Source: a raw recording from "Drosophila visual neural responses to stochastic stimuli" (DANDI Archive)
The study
The authors alter ion channel expression in single cell types of the fruit fly motion-detection circuit and ask how the timing of excitatory and inhibitory inputs sets the speed tuning of the direction-selective T4 and T5 cells. Mi1 is an excitatory medulla input to T4.

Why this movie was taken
It is one of many recordings of Mi1 responses in control flies and in flies with altered potassium channels, made to compare response dynamics. This living female overexpresses the potassium channel slowpoke in Mi1. Two-photon imaging (930 nm) of Mi1 neurons in the optic lobe; the single grey panel is GCaMP6f fluorescence, brighter when calcium rises. The session used visual stimuli, but what was shown during this clip, and when, is not stored; horizontal stripes or uniform flicker are probably stray stimulus light. The clip is an excerpt (raw frames 5069-5848 of 11576), with 4 raw frames averaged per frame: 195 frames, about 0.31 s apart, 0-59.69 s from clip start, assuming 13 Hz (the series header says 3 Hz). Stored frames appear already motion-corrected, which can leave black margins and jumps. Light smoothing, fixed contrast; scale not recorded; orientation may be rotated or mirrored.

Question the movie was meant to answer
Does the calcium signal of these Mi1 neurons change over time during the session, and if so where and how fast?

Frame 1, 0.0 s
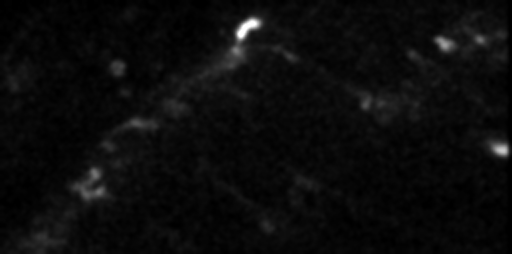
Mi1 neurons are columnar cells of the fly medulla, in principle one per column and so one per point in visual space. In other work, light increments silence glutamate release from L1, which relieves inhibition of Mi1, although GABA receptors share this sign inversion and Mi1 keeps its light responses when it alone lacks the glutamate-gated channel GluClα (PMC6845231). Mi1 then depolarizes, calcium enters its arbors in layers M1, M5 and M9-10, and its deep terminals release acetylcholine onto T4 dendrites, where the timing of this excitation against other inputs helps set speed tuning. Slowpoke is a BK-type potassium channel opened by depolarization and calcium. Extra copies in Mi1 would be expected to hasten repolarization and shorten responses, though the direction and size of the effect are what the experiment tests.

Here GCaMP6f reveals thin neurites linking brighter varicosities, including a branched cluster that looks like part of a synaptic arbor, while the surrounding neuropil is nearly dark. The small round profile away from the neurites may be a cell body or a process cut in cross-section; layers cannot be assigned with confidence. One short segment is far brighter than the rest, through higher calcium, more indicator or a thicker process in focus. A single frame cannot separate these, so this is only the starting level against which changes in each arbor can be judged.

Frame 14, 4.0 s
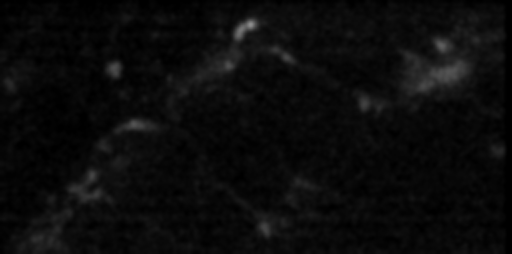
Individual Mi1 processes now change independently, which fits local calcium signals in separate columns, each seeing its own point in space. A varicosity near the edge of the imaged area loses most of its signal by 1.2 s, plausible for calcium clearance plus GCaMP6f unbinding, although the tissue also slips sideways then and cuts off its outer rim. The brightest segment dims to about a third by 1.2 s, is fully back at its starting level by 2.5 s, then dims again by 3.1 s, so that level was not simply fixed indicator content.

A barely visible neurite and neighbouring varicosities brighten at 2.8 s. By 3.4 s the neurite has faded, while a broad, diffuse region beside it builds from about 3.1 s and is strong at 4.0 s. This could be calcium entering a fine, unresolved arbor after its neurite. However, local tissue movement could also have brought another arbor into focus. The branched cluster and curved neurite elsewhere keep their form, arguing against a large whole-field focus shift. Without stimulus times, neither a light response nor a slowpoke effect can be assigned.

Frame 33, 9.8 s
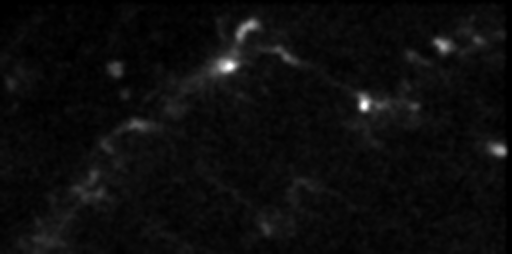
Calcium in these Mi1 arbors is rising and falling at different places and times. A varicosity at the edge of the imaged area brightens between 4.0 and 4.9 s and stays high to 6.8 s, while the curled segment that began brightest peaks on its own near 5.8 s. By 9.8 s, two varicosities near opposite ends of a thin neurite are far brighter than at 8.9 s, yet the neurite between them changes little. The branched cluster holds its form, so local calcium entry is likelier than refocusing. Whether the two belong to one cell is unclear.

The diffuse region fades over about 3 s, slower than GCaMP6f normally decays after a brief event. Calcium entry there was probably sustained or repeated, although slow tissue drift remains possible. At 8.0 s many processes change shape together and mostly recover by 8.9 s, indicating a brief shift in focus; dimming at that moment is not evidence of calcium loss.

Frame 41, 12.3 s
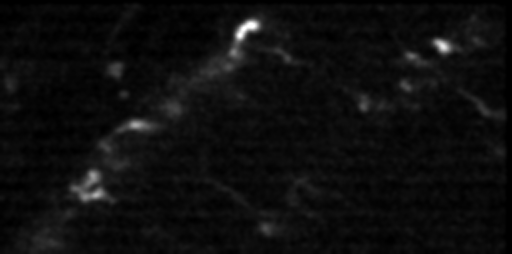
Activity in the Mi1 arbors passes from one set of processes to another, as expected if columns depolarize at different times. The two varicosities that lit up together at 9.8 s also fall together, dimming by 10.2 s and losing most of their signal by 10.8 s. This fits a shared brief calcium event, either in one cell or in two cells driven alike, followed by clearance and GCaMP6f unbinding. The curled segment instead surges by 10.8 s, peaks at 11.1 s, eases by 11.7 s and rises again by 12.3 s. A fainter bead then lies nearer to it than the lost varicosity did, so a small focus change may contribute there.

The edge varicosity fades more slowly, over about 2 s. The curved neurite brightens from 11.7 s, and the branched cluster follows from 12.0 s and rises further by 12.3 s with its shape kept, favouring calcium entry. A fine neurite stands out near the edge at 12.3 s, through calcium or focus. Faint stripes suggest stray stimulus light, too weak to explain these local rises; whether light drove them is unknown.

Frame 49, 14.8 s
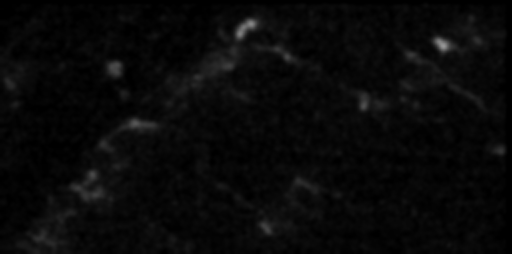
Several Mi1 arbors now complete a calcium rise together and then return to a lower level, unlike the earlier activity that moved from place to place. The branched cluster and the curved neurite both peak at 12.6 s, lose most of their excess signal by 13.2 s, and are nearly level from 13.5 to 14.8 s. The curled segment, already high, falls in the same step. Shared visual drive to several columns is a plausible cause, but the stimulus is unknown.

The arbors keep their outlines and the small round profile barely changes, so calcium clearance with GCaMP6f unbinding explains the fall better than a general loss of signal. A small focus change probably adds to it: by 13.2 s the fine neurite near the edge has lost its bent end, while a bead beyond it has become clearer.

A fall within about 0.6 s approaches the limit set by the indicator and frame averaging. Extra slowpoke could hasten repolarization, but without control flies this decay cannot be credited to it.

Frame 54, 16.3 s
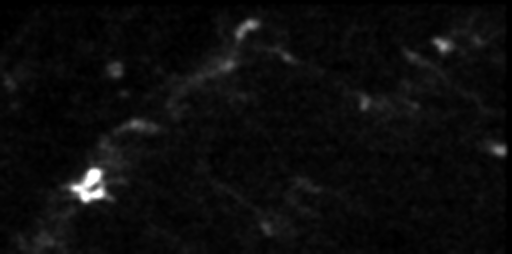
One branched Mi1 arbor now takes on a strong calcium load while its neighbours stay near their earlier level. The cluster is steady until 15.7 s, brightens sharply by 16.0 s and reaches the top of the display range by 16.3 s, so its true peak is hidden. All its lobes rise together and keep their arrangement, as expected if one depolarized arbor opens voltage-gated calcium channels throughout; refocusing alone would not readily do this. Short side processes also emerge at 16.3 s, probably fine branches filling with calcium.

The curved neurite, which peaked with this cluster at 12.6 s, has not followed by 16.3 s. They may belong to different cells that shared drive then, or to compartments of one cell that can differ in calcium.

The far-edge varicosity starts earlier, climbing from about 15.4 s to a peak at 16.0 s and dimming by 16.3 s. Differently timed column input is plausible, but a sideways slip of the tissue contributes to that last step, and missing stimulus times leave the cause open.

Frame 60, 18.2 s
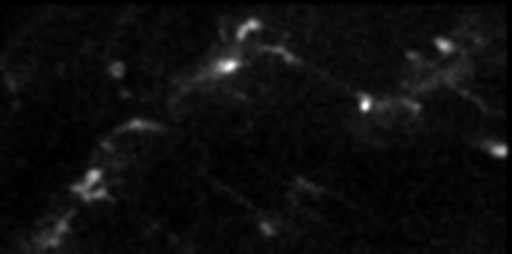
The branched Mi1 arbor clears most of its large calcium load while a second set of arbors becomes active. The cluster stays at the display limit through 16.6 s, drops steeply by 17.2 s and then levels off at more than twice its earlier level, with its outline intact. Calcium removal and GCaMP6f unbinding explain the fall, but the raised remainder suggests some continued entry, and the hidden peak prevents a true decay time. The curved neurite responds later and more weakly, rising from 16.6 s, peaking near 16.9 s and easing by 18.2 s.

At 18.2 s two separated varicosities jump together, the pair that co-activated at 9.8 s. Their recurrence, with matching time courses, strengthens the case for one cell with two arbors, or for shared drive. The edge varicosity, which had faded by 17.5 s, also rebounds sharply, suggesting renewed calcium entry. A diffuse region reappears near the fine neurite, whose visible course changes, so refocusing may contribute there. A repeating visual stimulus is possible, but two occurrences cannot establish it.

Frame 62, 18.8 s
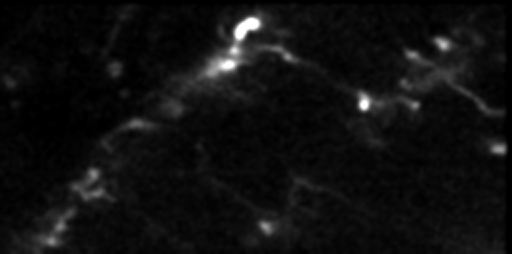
The curled Mi1 segment now takes on a large calcium load just after the varicosity pair. It brightens by 18.5 s and reaches the display limit by 18.8 s with its curl preserved, so calcium entry is the best explanation, though its peak is hidden. The same order, pair then curled segment, occurred at 9.8-10.8 s. This fits two columns driven in sequence, perhaps by a repeating stimulus, but this time the pair is still bright when the segment surges.

A bead between the segment and the nearer varicosity emerges at 18.5 s and strengthens by 18.8 s. Both are visible together, so the bead is a separate swelling, possibly on the segment's own neurite.

Part of the change is probably focus. The fine neurite regains the bent end it lost at 13.2 s, and faint processes appear far apart, while the branched cluster dims slightly. Scattered brightening of thin neurites is therefore weak evidence of calcium entry.

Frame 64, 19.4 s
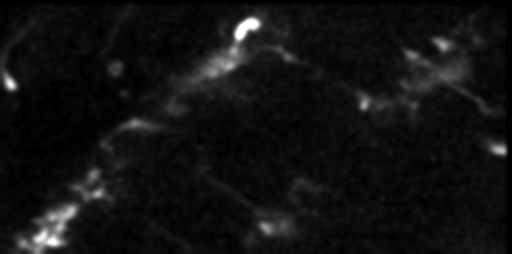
A Mi1 arbor just beyond the branched cluster, at the edge of the imaged area, now takes on calcium as the varicosity pair shuts down. It brightens in two steps, by 19.1 s and again by 19.4 s, and more of its lobes appear. The branched cluster and curved neurite change little, so local calcium entry is likely, although focus may help reveal the new lobes.

Both varicosities drop by 19.1 s, repeating their joint fall after 9.8 s and strengthening the case for one cell or shared drive. The curled segment stays at the display limit, so it has its own time course.

On the opposite side of the small round profile from the curled segment, a bead and its long neurite light up abruptly by 19.4 s. Calcium entry is plausible, but focus is also shifting: the fine neurite loses its sharp bend at 19.1 s, and diffuse material appears beside the bead near its base.

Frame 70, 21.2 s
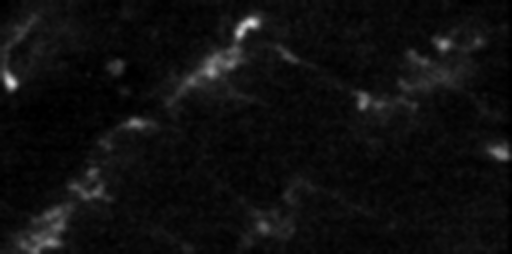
The edge Mi1 arbor clears its calcium while the neighbouring branched cluster has a separate, modest rise. The edge arbor falls from 19.4 s, loses much of its signal by 20.3 s, flickers up slightly at 20.9 s and dims further at 21.2 s. The branched cluster instead dips to 20.0 s, brightens by 20.3 s and fades after 20.6 s, and the curved neurite rises with it. Their joint activation, as at 12.6 s, fits shared drive or a common cell; the edge arbor's opposite course suggests another column or an independent compartment.

The varicosity pair flares together again at 20.6 s, well after its last joint fall, which further supports one cell or shared drive. This time the curled segment, already loaded, does not surge afterwards.

The curled segment eases only slowly until 20.9 s and drops by 21.2 s, and the bead with the long neurite also stays bright. Calcium entry there was probably sustained or repeated, since a single brief event should have decayed sooner. By 21.2 s the diffuse arbor beside the curled segment resolves into beaded processes and the fine neurite across the field nearly vanishes, so refocusing probably contributes to the final dimming.

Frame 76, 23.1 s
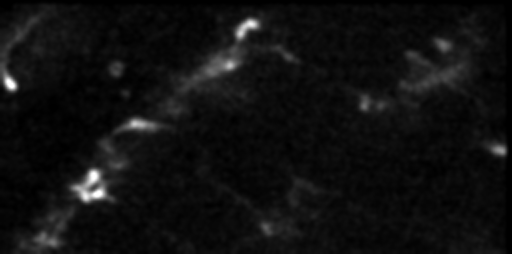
The branched Mi1 arbor takes on another large calcium load, and this time the curved neurite rises with it. Both are weak to 22.8 s, then the cluster jumps to the display limit within one frame while the neurite brightens strongly and a bead between them emerges. The lobes keep their arrangement, and the small round profile changes little at that step, so calcium entry after depolarization is the best explanation. At 16.3 s the neurite lagged; their joint rise now strengthens the case for shared drive or one cell, though neither is established. The edge arbor stays low after fading by 21.8 s. The nearer varicosity of the pair brightens by 23.1 s while its distant partner hardly changes, so the two are not strictly tied, or a second process overlaps there.

The curled segment, the bead with the long neurite and the edge varicosity dim around 21.5-21.8 s and later recover. The round profile dims too, and the thin neurite beyond the curled segment becomes continuous, then breaks by 22.2 s. A focus shift therefore probably explains much of this shared dip, though the bead's very strong recovery may include renewed calcium entry.

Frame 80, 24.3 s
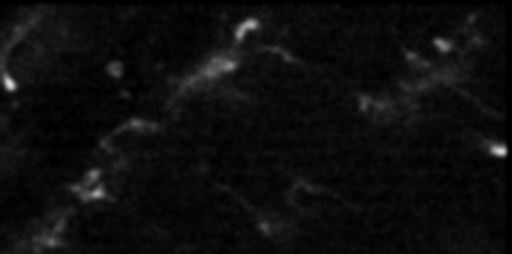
The branched Mi1 arbor and the curved neurite clear their shared calcium load together. Both peak at 23.4 s, as does the bead between them, then fall steeply by 23.7 s and more gradually to 24.3 s. Matching rise and decay strengthens the case for one cell or shared drive. Calcium removal and GCaMP6f unbinding explain the fall, since the outlines persist and the small round profile does not dim. The cluster's peak is clipped, so no decay time follows, and nothing can be credited to slowpoke. Its upper lobe ends dimmer than one lower lobe, through uneven clearance or slight refocusing.

The arbor beyond the cluster also rises modestly at 23.4 s and then fades, so it shares some of this drive.

The curled segment returns to the display limit at 23.4-23.7 s, then eases, while the bead with the long neurite dims by 24.3 s and the edge varicosity brightens gradually, probably through new calcium entry. Nearby, the diffuse region weakens as a fine neurite lengthens, so some refocusing is likely there.

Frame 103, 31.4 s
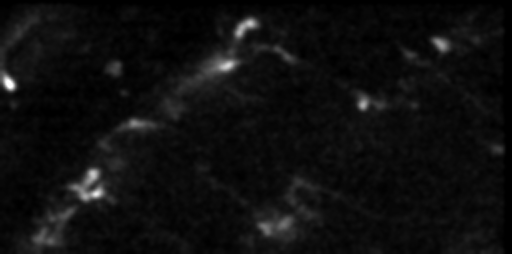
Several separated Mi1 arbors take on calcium together by 31.4 s. The branched cluster fades to 25.5 s and stays weak through 30.2 s, then brightens strongly by 31.4 s with all its lobes in place. The small round profile barely changes, so depolarization and calcium entry explain this best. The paired varicosities brighten together by 31.4 s, as at 9.8 and 18.2 s, and had already done so more strongly at 29.5 s, when the curled segment surged in the same frame; both events were over within about 0.6 s. The repeated joint rises add support for a common cell or shared drive.

The curled segment also surges by itself near 27.4 s. The curved neurite brightens at 26.8-27.7 s while the cluster stays weak, then barely follows the cluster's surge. This weakens the one-cell idea, although compartments of one cell could still differ.

The bead with the long neurite dims to 28.0 s, then rebounds by 28.9 s and stays bright to 31.4 s, suggesting sustained or repeated entry. The edge varicosity instead nearly vanishes at 28.9 s, returns briefly at 30.5 s and fades again. New lobes near the fine neurites at 31.4 s may be partly refocusing, since the diffuse region is lost as they appear.

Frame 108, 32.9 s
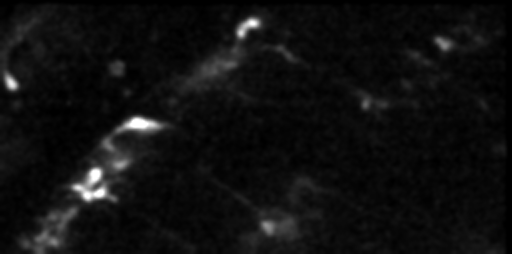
The branched Mi1 arbor takes on calcium twice in quick succession, with different partners each time. It peaks at 31.7 s as the arbor beyond it also brightens, and both then fade by 32.3 s. The cluster rises again by 32.6 s and reaches the display limit at 32.9 s. This time the curved neurite and the bead between them surge with it, as at 23.4 s, while the arbor beyond changes little. Outlines hold and the small round profile stays steady, so calcium entry is the best explanation. Changing partners suggest overlapping branches of different cells, or one cell whose compartments are not always recruited together.

The varicosity pair dims from 31.7 s, and the curled segment follows with a rise at 32.9 s. The order resembles 9.8 and 18.2 s, but the lag is longer, the intervals differ, and at 29.5 s pair and segment rose in the same frame, which weakens a fixed sequence or simple periodic drive. The bent neurite brightens briefly at 31.7 s, through calcium or focus.

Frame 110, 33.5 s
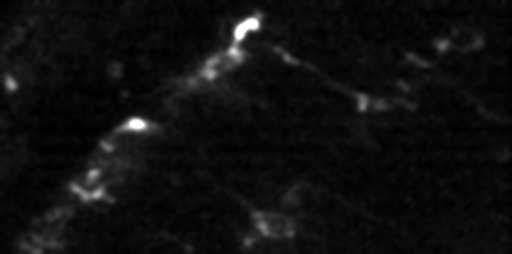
The branched Mi1 arbor begins clearing calcium while the curved neurite it activated with, and the curled segment, are still rising. By 33.2 s the cluster has dimmed with its lobes in place, and the bead between cluster and neurite weakens with it, so calcium removal and GCaMP6f unbinding probably start the fall. The neurite's main swelling peaks about one frame later, at the display limit, so its compartment is either driven longer or cleared later.

By 33.5 s a focus shift complicates the further loss. The diffuse arbor beside the curled segment resolves into beaded processes, the thin neurite beyond becomes continuous, and the bead with the long neurite dims, much as around 21.2-21.8 s. Dimming at this step, including the neurite's decline and the bead's disappearance, is therefore weak evidence of clearance. The curled segment dimmed during that earlier shift but brightens now, favouring some calcium entry. It also appears joined to the beaded arbor, which may belong to the same cell.

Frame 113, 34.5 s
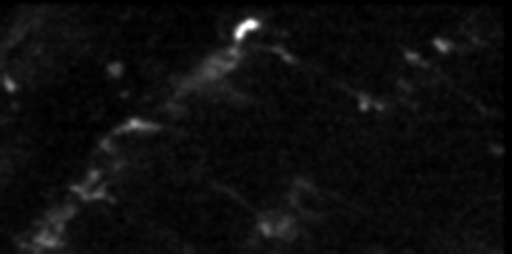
The curved Mi1 neurite and the branched cluster now clear most of the calcium they took on together. The neurite's swelling holds at the display limit through 33.8 s, drops sharply by 34.2 s and dims further by 34.5 s, so part of its earlier decay was probably hidden. The cluster changes little to 33.8 s, then falls in step, as it did after 23.4 s, adding support for a common cell or shared drive.

The tissue meanwhile seems to return toward its earlier focus: the beaded arbor beside the curled segment blurs again, the thin neurite beyond it breaks up, and the small round profile brightens slightly. Because neurite and cluster keep fading, calcium removal and GCaMP6f unbinding explain their loss better than refocusing alone.

The curled segment eases but still touches the display limit at 34.5 s, suggesting sustained or repeated entry. The arbor beyond the cluster does not share the fall. The bead with the long neurite loses about half its signal at 34.5 s; because focus has already returned by then, clearance after a long activation is likely.

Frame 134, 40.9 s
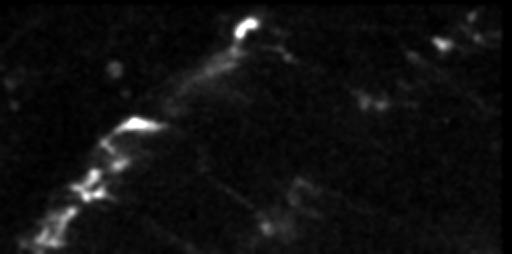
The branched Mi1 arbor, curved neurite, bead between them and arbor beyond have all taken on calcium by 40.9 s, when the curled segment is also back at the display limit. The neurite, bead and curled segment rise first, by 40.6 s, and the cluster and the arbor beyond follow one frame later. The small round profile stays steady and the lobes keep their arrangement, so depolarization and calcium entry explain this best, plausibly through visual drive reaching several columns in close succession.

Before that, the arbors acted separately. The bead with the long neurite goes dark by 35.1 s. By 35.7 s the curved neurite surges with the bead beside it while the cluster stays weak, and both fade by 36.6 s. That bead therefore probably belongs with the neurite, and one cell spanning neurite and cluster again looks less certain. At 37.5 s the cluster rises modestly without the neurite. The swelling next to the farther varicosity of the pair flares at 37.2-37.8 s, far more than either member of the pair, so it probably belongs to another cell; the pair rises weakly but together.

The bent neurite brightens along its hook at 39.7-40.0 s and fades by 40.9 s, probably a brief calcium event, though focus may contribute.

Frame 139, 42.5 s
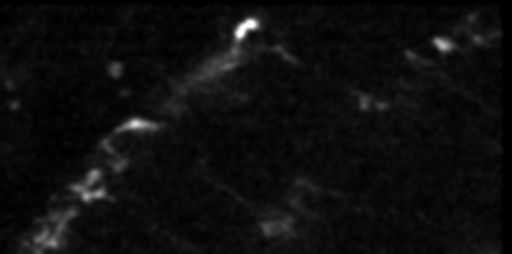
The branched Mi1 arbor, the curved neurite and the arbor beyond clear the calcium they took on together, but in a staggered order. The neurite eases first, by 41.2 s, while the cluster is still brightening. Neurite, cluster and bead then drop steeply by 41.5 s. The neurite levels off by 41.8 s and recovers slightly by 42.5 s, whereas the cluster and the arbor beyond decline more gradually to the end. Columns released from drive one after another could produce this, as could compartments with different calcium loads or clearance; clipped peaks prevent comparing true decay rates.

Calcium removal and GCaMP6f unbinding explain the loss best, since the lobes keep their arrangement and the small round profile stays steady. The curled segment remains at the display limit, so its entry is probably sustained or repeated. Across the field, a bead at the end of a thin straight neurite gives way to a diffuse patch, where local refocusing is likelier than a simple calcium change.

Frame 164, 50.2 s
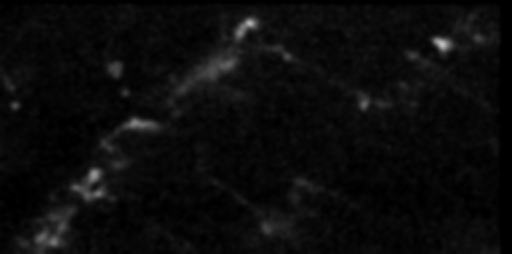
The curled Mi1 segment again takes on calcium just after a separate set of swellings, repeating the order seen around 9.8, 18.2 and 31.4 s. At 44.9 s the varicosity pair, the neurite between them near the segment and a side swelling brighten together while the segment is dimmer than at 42.5 s. Their matched rise and fall along one path make a single cell with two separated arbors the likeliest reading. By 45.5 s they have faded, and by 46.2 s the segment reaches the display limit, then declines. Columns driven in sequence could produce this recurring order, as could circuit timing between cells; unknown stimuli leave both open.

The branched cluster peaks at 46.5 s and fades by 48.6 s, while the curved neurite barely changes until a small rise at 48 s. Yet at 49.5-49.8 s cluster, neurite and the bead between them surge together and fall by 50.2 s. Coupling between these arbors is therefore variable rather than absent. The lobes hold their arrangement, which favours calcium entry.

By 50.2 s the neurite beyond the segment becomes more continuous, and a bead sharpens from the diffuse patch across the field. Slight refocusing therefore probably adds to the segment's final dimming.

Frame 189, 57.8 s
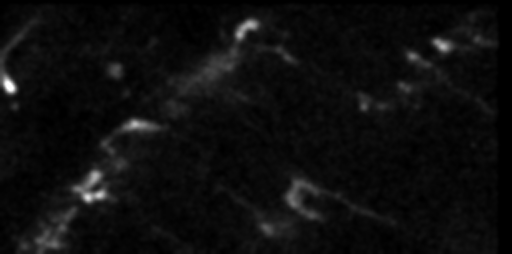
Three separated Mi1 arbors become active within one frame of each other, by 57.8 s, after several seconds in which activity was weaker and local. The branched cluster fades to 52.6 s and rises only slightly at 53.2-54.2 s, while the curved neurite peaks near 53.5 s at about twice its 52.3 s level; both are weak again by 55.4 s. The curled segment instead pulses alone near 56.0 s. Between 56.6 and 57.8 s the bent neurite brightens first, by 57.5 s, along its hook and tail; the cluster then surges with its lobes in place and the bead with the long neurite, dark for over 20 s, jumps to the display limit.

At 56.6 s the diffuse arbor turns beaded and the neurite beyond the curled segment becomes continuous, so focus shifts briefly, then returns. Yet all three are also far brighter than at 55.4 s, when focus was similar, and the round profile is back at its usual level. Calcium entry is therefore likelier, probably spreading through whole processes. The curved neurite rises only slightly, and the curled segment, after a brief pulse at 57.5 s, is already falling, suggesting that only some columns were driven; whether by light is unknown.

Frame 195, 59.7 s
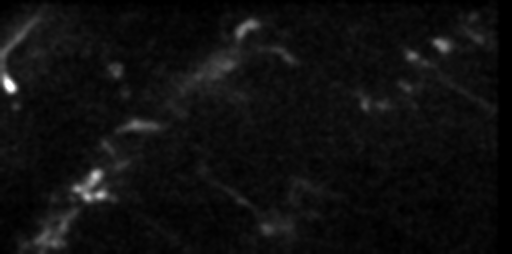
The three Mi1 arbors that took on calcium together now part ways. The bent neurite clears first, fading stepwise along hook and tail from 58.2 s to near invisibility by 59.4 s. Its outline persists as it dims, favouring calcium removal and GCaMP6f unbinding. The bead with the long neurite stays at the display limit and its neurite becomes more prominent, so entry there is probably sustained or repeated.

The branched cluster instead pulses twice: it peaks at 58.2 s, dips by 58.8 s and surges again by 59.1-59.4 s with its lobes in place, so this arbor is probably driven twice within about 1.2 s. The arbor beyond changes no more than it did over the preceding seconds, so it shows no clear part in either pulse.

At 59.7 s the cluster and curled segment dim together while the process between cluster and curved neurite fragments and the round profile looks more ring-like, so refocusing may add to this final loss. Calcium thus changes locally within 0.3-0.6 s, but neither light nor slowpoke can be assigned as the cause.

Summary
Mi1 neurons are columnar medulla cells. In other work, light increments relieve inhibition, mainly glutamatergic from L1 but partly GABAergic (PMC6845231), so Mi1 depolarizes, takes up calcium and releases acetylcholine onto T4. Here GCaMP6f shows calcium rising and falling in separate Mi1 arbors, sometimes alone and sometimes together. The branched cluster surges by 16.3 s while the nearby curved neurite follows only late and weakly; both rise at 23.1 s and clear steeply by 23.7 s. They surge together again at 32.9 s and are weak by 34.5 s, while the curled segment stays bright. The paired varicosities flare together repeatedly, for example at 9.8, 18.5, 20.6, 29.5, 31.4 and 44.9 s. Several arbors activate jointly at 40.9 s, and three near 57.8 s, before diverging: by 59.7 s the bent neurite has faded, but the bead with the long neurite remains bright. Fast falls fit calcium removal and GCaMP6f unbinding; long plateaus suggest sustained or repeated entry. Focus shifts, notably around 8.0, 21.5, 33.5 and 56.6 s, explain some changes, and slow sideways movement trims the edge varicosity. Neither visual drive nor a slowpoke effect can be assigned.

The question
Yes, Mi1 calcium changes over time; the movie answers where clearly and how fast only partly. The strongest evidence is the branched cluster, which surges between 15.7 and 16.3 s and falls steeply by 17.2 s to a still raised level, then jumps within one frame near 23.1 s and clears between 23.4 and 24.3 s, with its lobes in place and the small round profile steady. The curled segment, curved neurite, paired varicosities and bead with the long neurite change on their own schedules. Rises and steep falls take about 0.3-0.6 s, but some responses last seconds. These are limits set by averaging, indicator kinetics and clipped peaks; a 3 Hz rate would make every time about fourfold longer. Signals in one control clip and two other slowpoke clips persist over comparable times, but stimuli are unmatched, so this neither supports nor excludes a channel effect.

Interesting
1. The branched cluster and curved neurite couple variably: together at 12.6, 23.4, 32.9, 40.9 and 49.5 s, but largely apart at 16.3, 35.7 and 46.5 s. Over the clip their correlation is moderate (0.52), whereas the neurite and the bead beside it move almost as one (0.91). They could be compartments of one cell or neighbouring cells sharing some input. Variable coupling is well supported; its cause is not. Sparse labelling with volumetric imaging would test it.

2. The paired varicosities and the neurite between them share one time course (correlation 0.89, no lag), so they are probably two arbors of one Mi1 cell. They tend to brighten about 0.3-1.2 s before the curled segment, around 9.8, 18.2, 31.4 and 44.9 s; this relation is stronger than in time-shifted comparisons and survives leaving out the largest episode, so pure chance is unlikely. Yet both rise in the same frame at 29.5 s, and the pair's weak rise at 37.5 s has no clear follower. Sequential columns crossed by a stimulus, or shared drive with different delays, could explain it. Confidence is moderate for the order and low for the cause. Recorded stimulus times and receptive-field mapping would test it.

3. The curled segment (18.8-20.9 s) and the bead with the long neurite (19.4-24.0 and 57.8-59.7 s) stay bright despite extra slowpoke, which might be expected to shorten responses. In other work, Mi1 calcium holds a plateau during sustained light (PMC13211874), so lasting or repeated input could explain this, as could slow clearance or uneven channel expression. Prolonged signal is fairly certain; its cause is not. Voltage imaging with brief flashes, channel tagging and matched controls would test it.

